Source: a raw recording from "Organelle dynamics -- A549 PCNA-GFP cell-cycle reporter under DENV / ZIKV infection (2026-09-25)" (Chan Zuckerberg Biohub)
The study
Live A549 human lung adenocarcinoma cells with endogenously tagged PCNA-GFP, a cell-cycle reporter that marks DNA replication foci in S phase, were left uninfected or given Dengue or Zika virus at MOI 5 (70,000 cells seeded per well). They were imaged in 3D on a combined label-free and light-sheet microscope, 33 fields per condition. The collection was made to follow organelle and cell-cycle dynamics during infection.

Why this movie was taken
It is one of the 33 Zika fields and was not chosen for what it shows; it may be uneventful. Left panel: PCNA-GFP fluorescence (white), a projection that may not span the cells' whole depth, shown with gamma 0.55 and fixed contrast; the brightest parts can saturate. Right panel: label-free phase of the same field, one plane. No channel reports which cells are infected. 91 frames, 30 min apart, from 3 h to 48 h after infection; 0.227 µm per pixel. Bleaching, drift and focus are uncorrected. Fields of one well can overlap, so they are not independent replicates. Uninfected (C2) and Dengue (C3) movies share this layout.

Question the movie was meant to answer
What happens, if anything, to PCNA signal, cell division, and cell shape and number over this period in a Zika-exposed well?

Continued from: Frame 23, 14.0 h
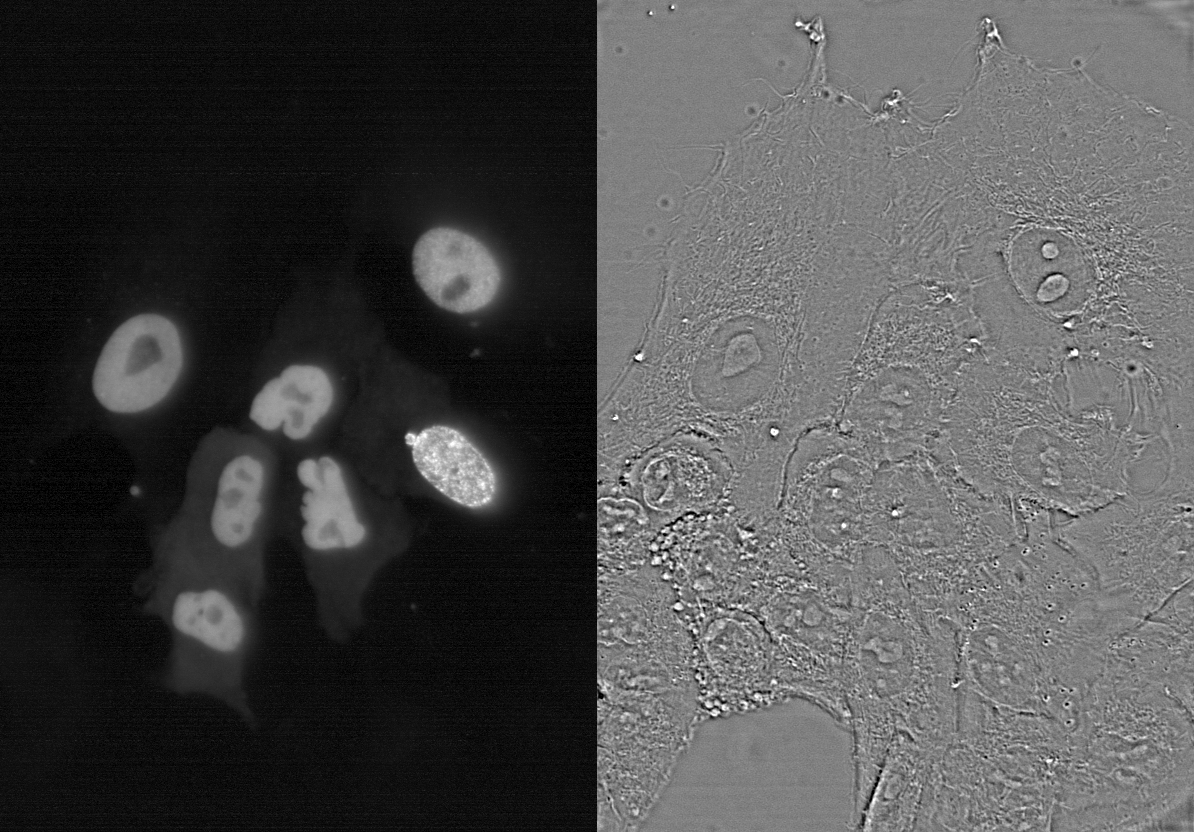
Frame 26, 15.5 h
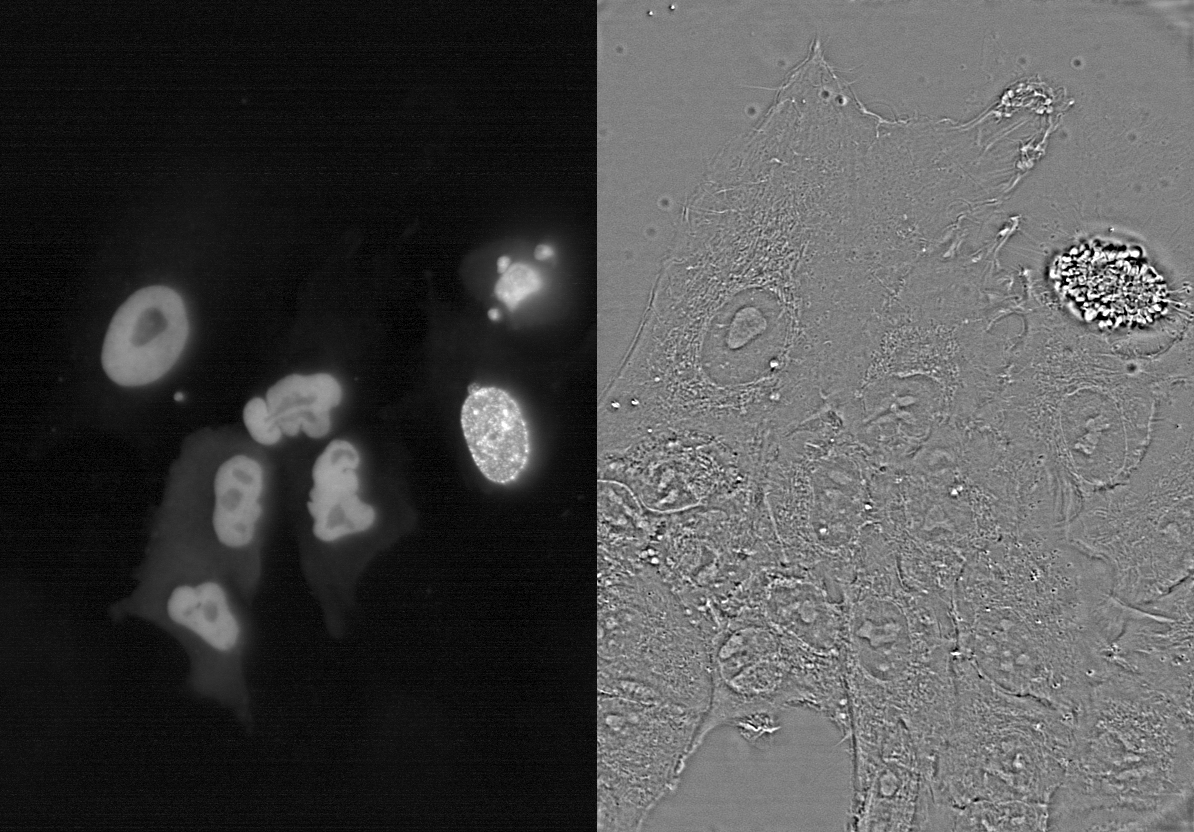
The large spread cell beside the upper one is dying, and apoptosis fits best. At 14.5 h it was still flat, but by 15.0 h it had contracted into a heavily blebbed mass with a creased nucleus. By 15.5 h it was compact and refractile, leaving adhesion remnants behind, with PCNA concentrated in a shrunken nucleus and several small bodies. This suggests nuclear condensation and fragmentation; mitosis would have dispersed PCNA through the cell. Its foci had faded by about 13.5 h, some 1.5 h before collapse, so aborted replication or a damage response may have preceded death. Zika could be responsible, but one death without an infection marker cannot show that.

Its neighbour keeps replicating, 9 h after I first saw foci, with brighter clusters and a peripheral rim supporting mid S. In the nearer pair, one nucleus pushes out a rounded lobe and stays without foci. The recent PCNA-poor daughters lost most of their blebs as they settled, favouring normal respreading over stress.

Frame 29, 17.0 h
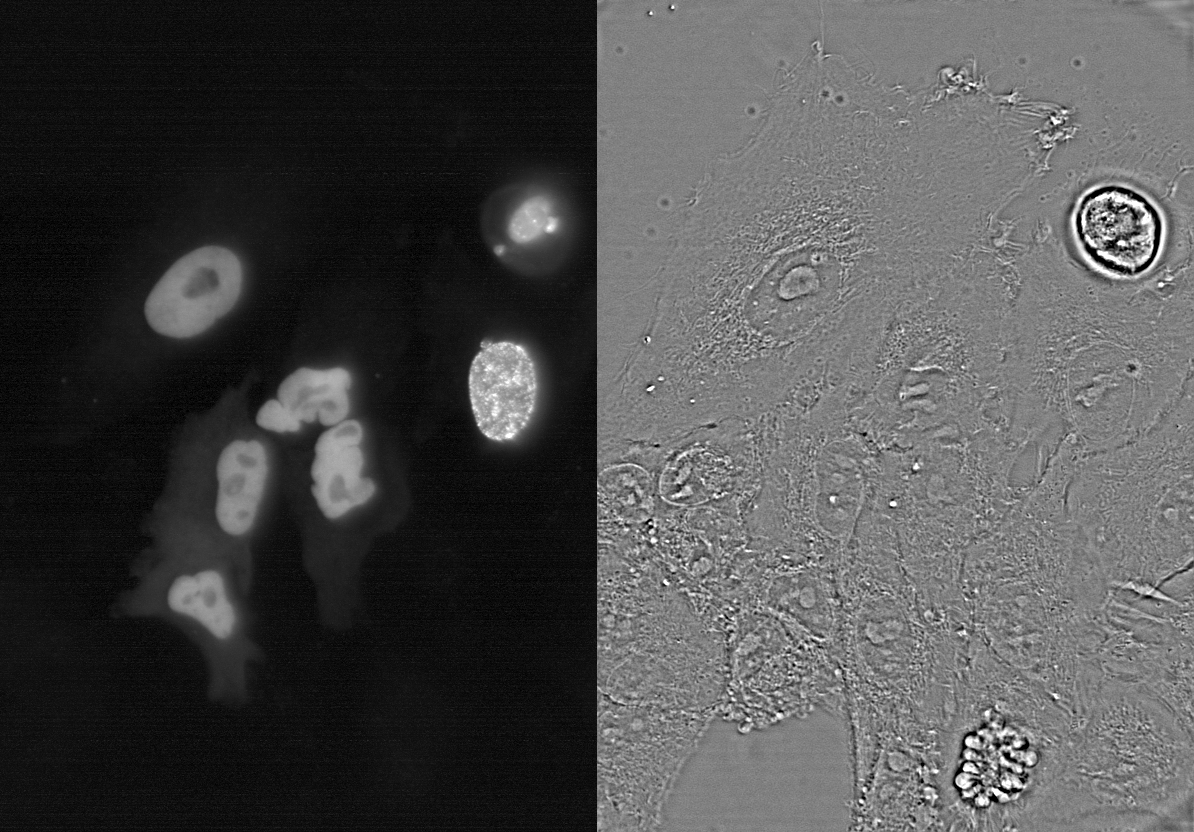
The dying cell has passed from violent blebbing into a rounded, smooth-edged stage. By 16.0 h it had pulled its blebs into a refractile sphere, which persists. PCNA remains in its shrunken nucleus and adjacent small bodies, with some in the cytoplasm, so its plasma membrane has probably not fully ruptured. Some bodies draw in against the nucleus, though overlap as the cell rounds could contribute.

A second cell, at the bottom margin and PCNA-poor, erupts into large blebs by 16.5 h and contracts into a blebbed cluster by 17.0 h. Apoptosis is likely, but without visible PCNA or a metaphase plate, blebbing around mitosis remains possible. Zika cannot be assigned as the cause.

The S-phase cell still carries many foci and a peripheral rim 10.5 h after foci were first seen. That is not unusual here: uninfected cells of this line keep foci for about 15 h or more. It and the upper spread cell shift toward the vacated space, the latter spreading over old adhesion remnants. The pairs still lack foci; the nearer nucleus's lobe narrows but stays attached.

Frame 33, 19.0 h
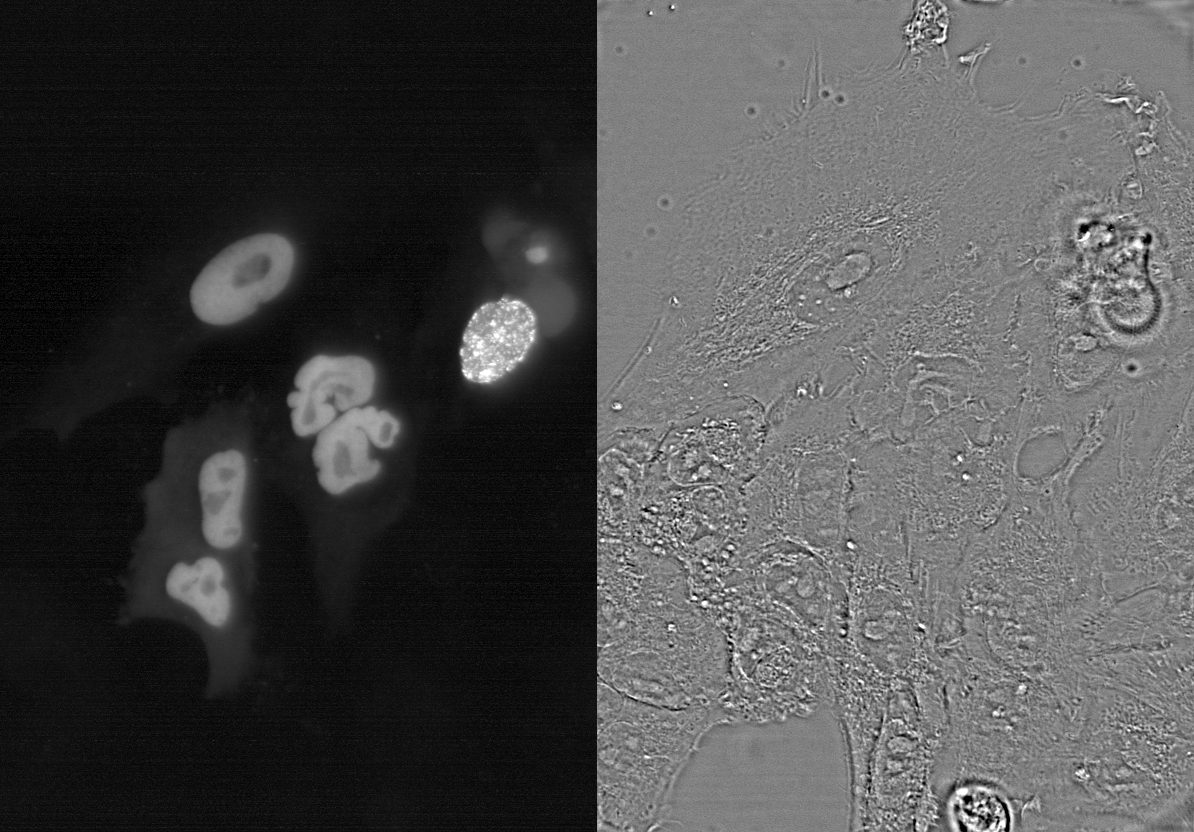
The first dying cell has moved from quiet rounding into late breakdown. Its smooth sphere broke into renewed blebs by 18.0 h, and by 18.5 h these had swollen into a few large, pale balloons. Dilute PCNA fills them while the nuclear signal shrinks to a small spot and the adjacent bright bodies disappear, suggesting leakage through a failing nuclear envelope. The balloons still hold PCNA, so their membranes are not fully open; secondary necrosis may be approaching. The second blebbing cell seems to return at the margin as a refractile sphere, repeating the first cell's sequence and strengthening apoptosis.

The S-phase cell keeps bright foci 12.5 h after I first saw them, now with larger clusters, consistent with mid-to-late S. In the nearer pair, one nucleus folds its lobe into a horseshoe and the other extends a ring-like lobe, without foci. Zika factories are known to indent nuclei elsewhere, but these daughters have been lobed since their nuclei reformed after the 3.5 h division, the farther pair was lobed at 3 h, and uninfected daughters of this line are often lobed too. The upper spread cell advances over the vacated substrate.

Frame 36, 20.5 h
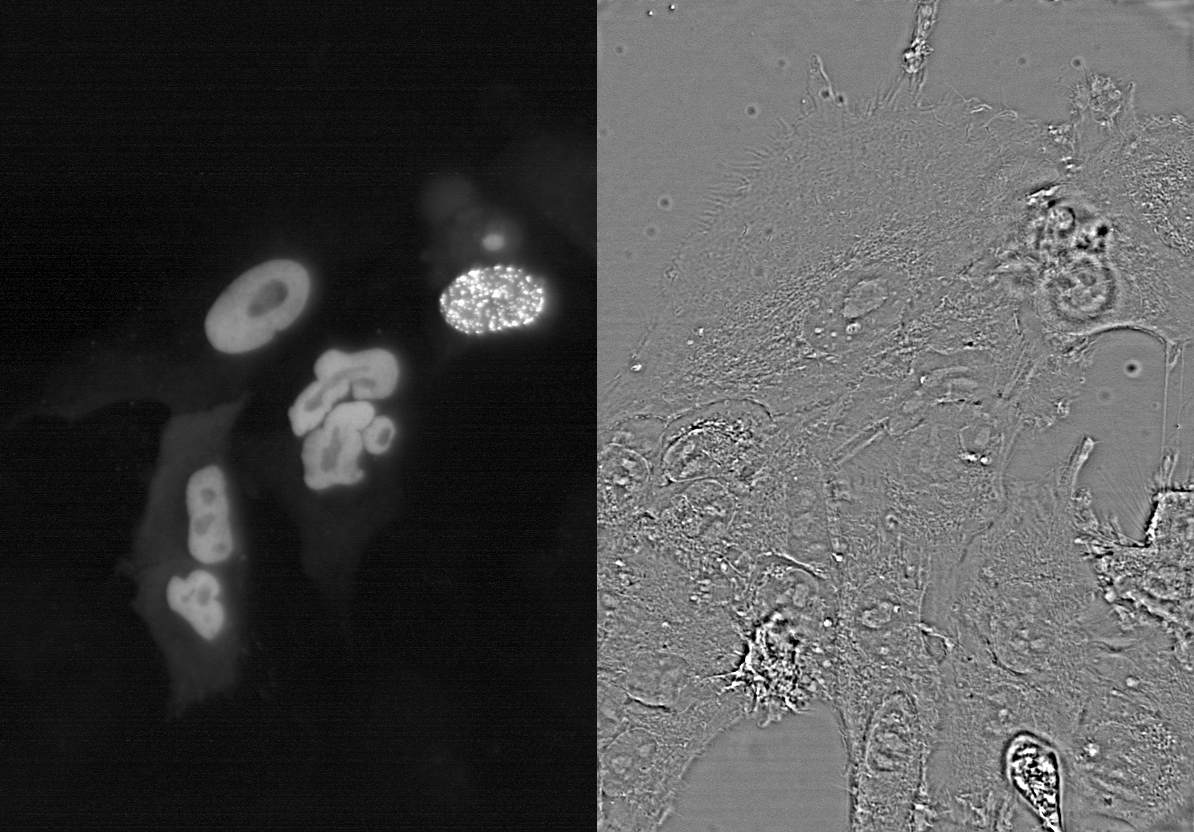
The first dying cell's balloons remain intact. The large one nearest the S-phase nucleus keeps its round outline in phase through 20.5 h; its dilute PCNA is hard to follow only because the far brighter S-phase nucleus has moved across it. The other balloons and the small nuclear remnant also retain PCNA. Nuclear contents have therefore leaked into the cytoplasm while the plasma membrane still holds them, the state before secondary necrosis.

The S-phase cell still replicates its DNA 14 h after foci appeared. Its nucleus rotated while foci became more discrete, many along its edge, suggesting later S. A wide gap opened below it as it withdrew and a PCNA-poor neighbour contracted abruptly by 20.0 h, leaving taut fibres.

Another PCNA-poor cell, beside the older gap, collapsed into a spiky, blebbed mass by 20.0 h; death or mitotic rounding is possible. In the nearer pair, the horseshoe nucleus unfolded. The other's ring-like lobe is better read as a lobe around a nucleolus, now nearly pinched off. Neither shows foci, and Zika's role remains unresolved.

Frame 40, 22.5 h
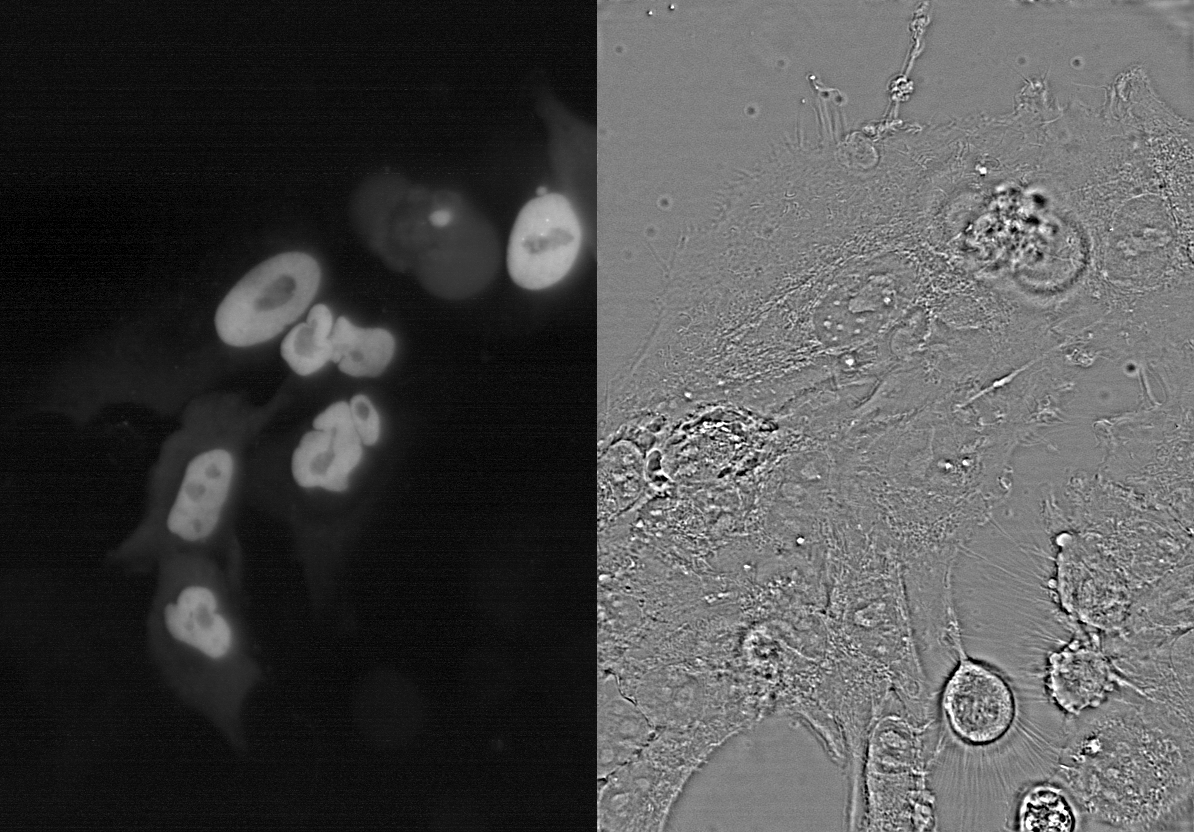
The long-tracked S-phase cell has finished copying its DNA and entered G2. Its PCNA foci became fewer and larger by 21.0 h, as late-replicating domains finished; only a scattering remained at 21.5 h, and by 22.0 h its nucleus was smooth and bright as unloaded clamps rejoined the diffuse pool. S phase therefore lasted about 15 to 16 h, no longer than in uninfected cells of this line, where I followed S phases of about 15 to 18 h. Its small attached body persists.

The first dying cell still holds PCNA in its balloons; the one the S-phase nucleus had covered is clear of it again and swelling, so the plasma membrane remains closed.

By 22.5 h a PCNA-poor cell has rounded on radiating retraction fibres, with dim PCNA spread throughout; mitosis fits, though no plate is clear. Two neighbours contracted with blebbed edges, cause unclear. The earlier spiky cell dwindled to a granular remnant, favouring death.

Both pairs still lack foci 18.5 h after the nearer pair's division; in that pair, one nucleus is constricted almost in two. Nothing identifies Zika as responsible.

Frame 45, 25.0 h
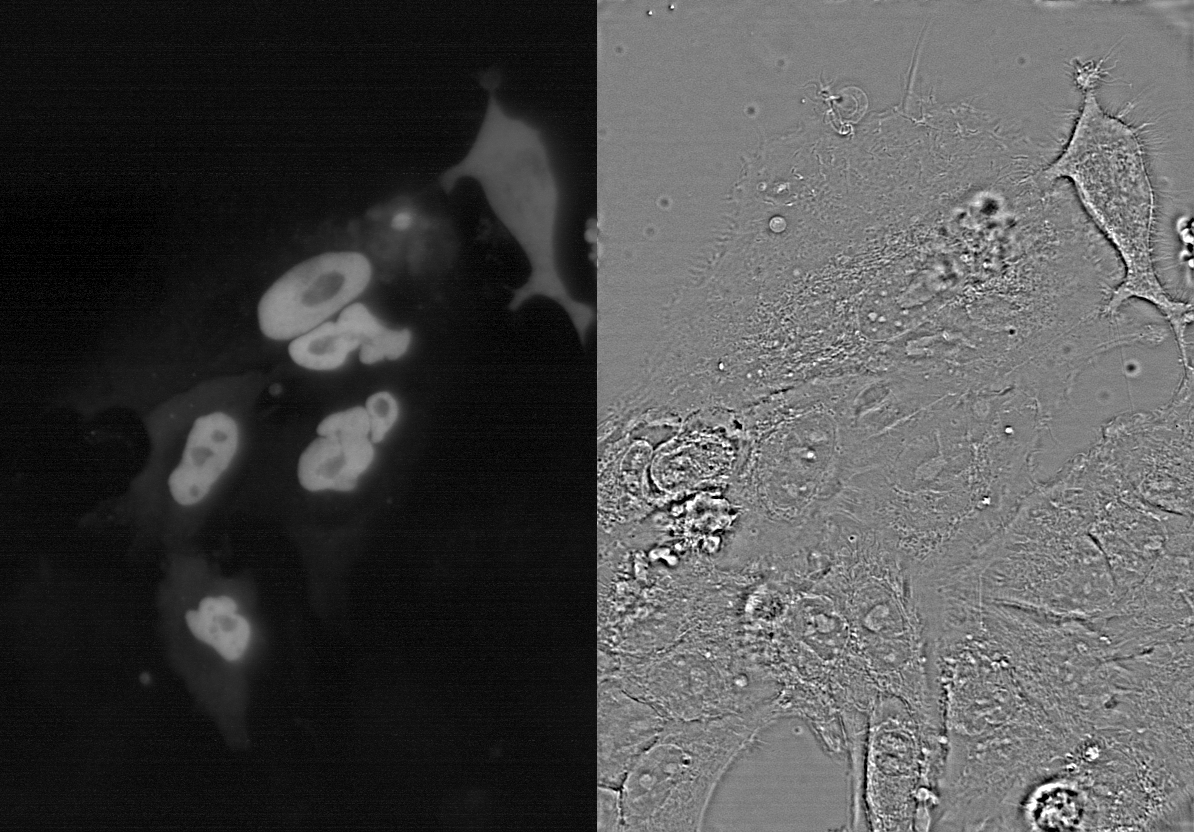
The long-tracked cell has probably entered mitosis about 3 h after its replication foci disappeared. Its nucleus stayed sharply bounded and PCNA-rich through 24.5 h; by 25.0 h PCNA filled the whole cell with no nuclear boundary, as expected after nuclear envelope breakdown. The cell has contracted onto retraction fibres but is still angular, so rounding may be incomplete. No plate is visible, and death with nuclear leakage remains possible.

The first dying cell lost its large balloons at 24.0 h in both PCNA and phase, now making membrane rupture and secondary necrosis likely. A nuclear remnant retains PCNA.

The rounded PCNA-poor cell blebbed at 23.0 h, then flattened by 23.5 h, favouring mitotic exit over death, though I cannot resolve two daughters. Its contracted neighbours also respread, and cells closed the gap. Another PCNA-poor cell formed a blebbed cluster at 25.0 h, mitosis or death unclear.

Both lobed pairs still lack foci, 21 h after the observed division, consistent with prolonged G1 or arrest. Zika's role remains untestable here.

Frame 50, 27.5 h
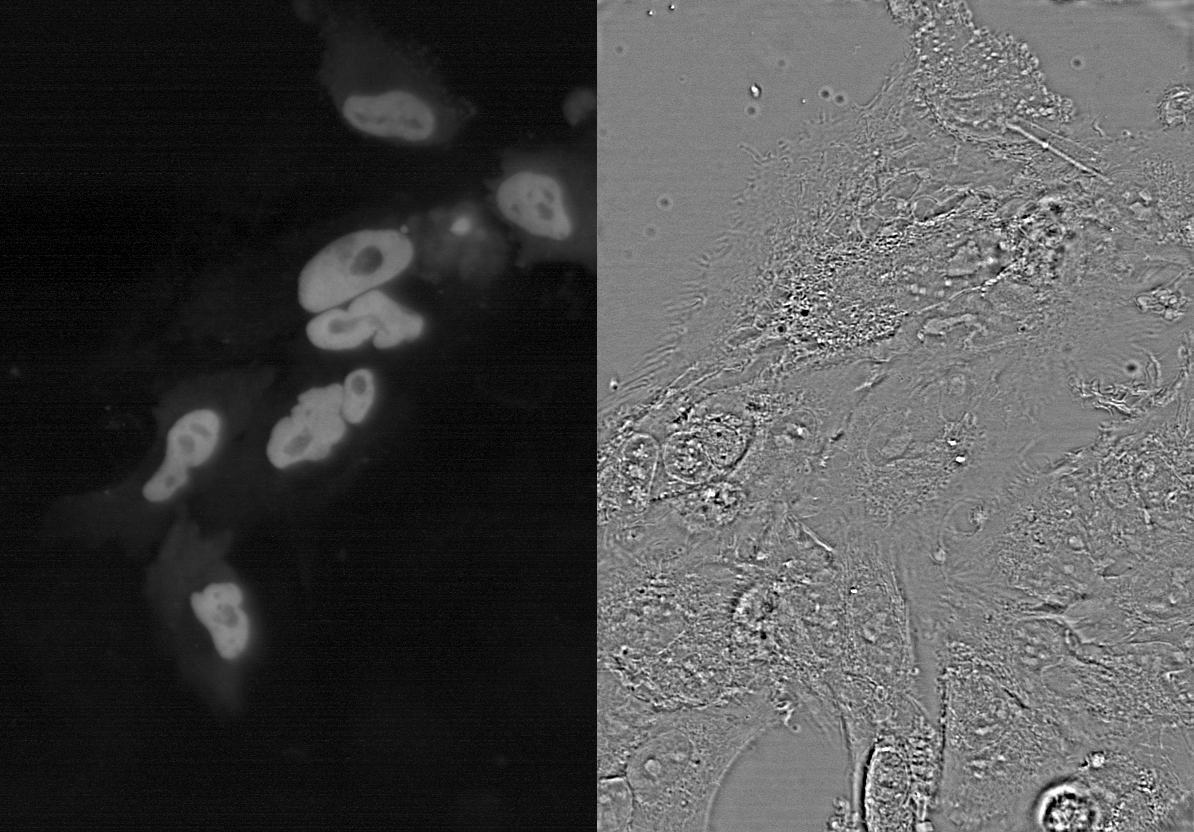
The long-tracked cell has divided, which settles mitosis over death at 25.0 h. By 25.5 h it was two rounded cells filled with PCNA, so it went from an intact nucleus to two daughters within about an hour. By 26.0 h the daughters had PCNA-enriched nuclei, showing reformed envelopes and renewed import, and they were elongating with blebbed surfaces. They then flattened as their nucleoli sharpened. A thin, straight bridge still joined them in phase at 27.5 h, so abscission is probably incomplete. One whole passage from S phase through a G2 of about 3 h to division has thus been completed in this well.

The first corpse's nuclear remnant and a dim PCNA halo persist and shift with the upper spread cell, perhaps attached to it or engulfed; its contents have not fully escaped. A PCNA-poor cell at the right margin contracted at 25.5 h, blebbed at 26.0 h and had flattened by 26.5 h, resembling mitotic exit, though no daughters are resolved. The PCNA-poor cluster from 25.0 h did not respread: it rounded by 26.0 to 26.5 h and shrank to a granular body, favouring death.

Both lobed pairs remain without foci, now 23.5 h after the nearer pair divided, strengthening prolonged G1 or arrest. Zika's involvement remains unknown.

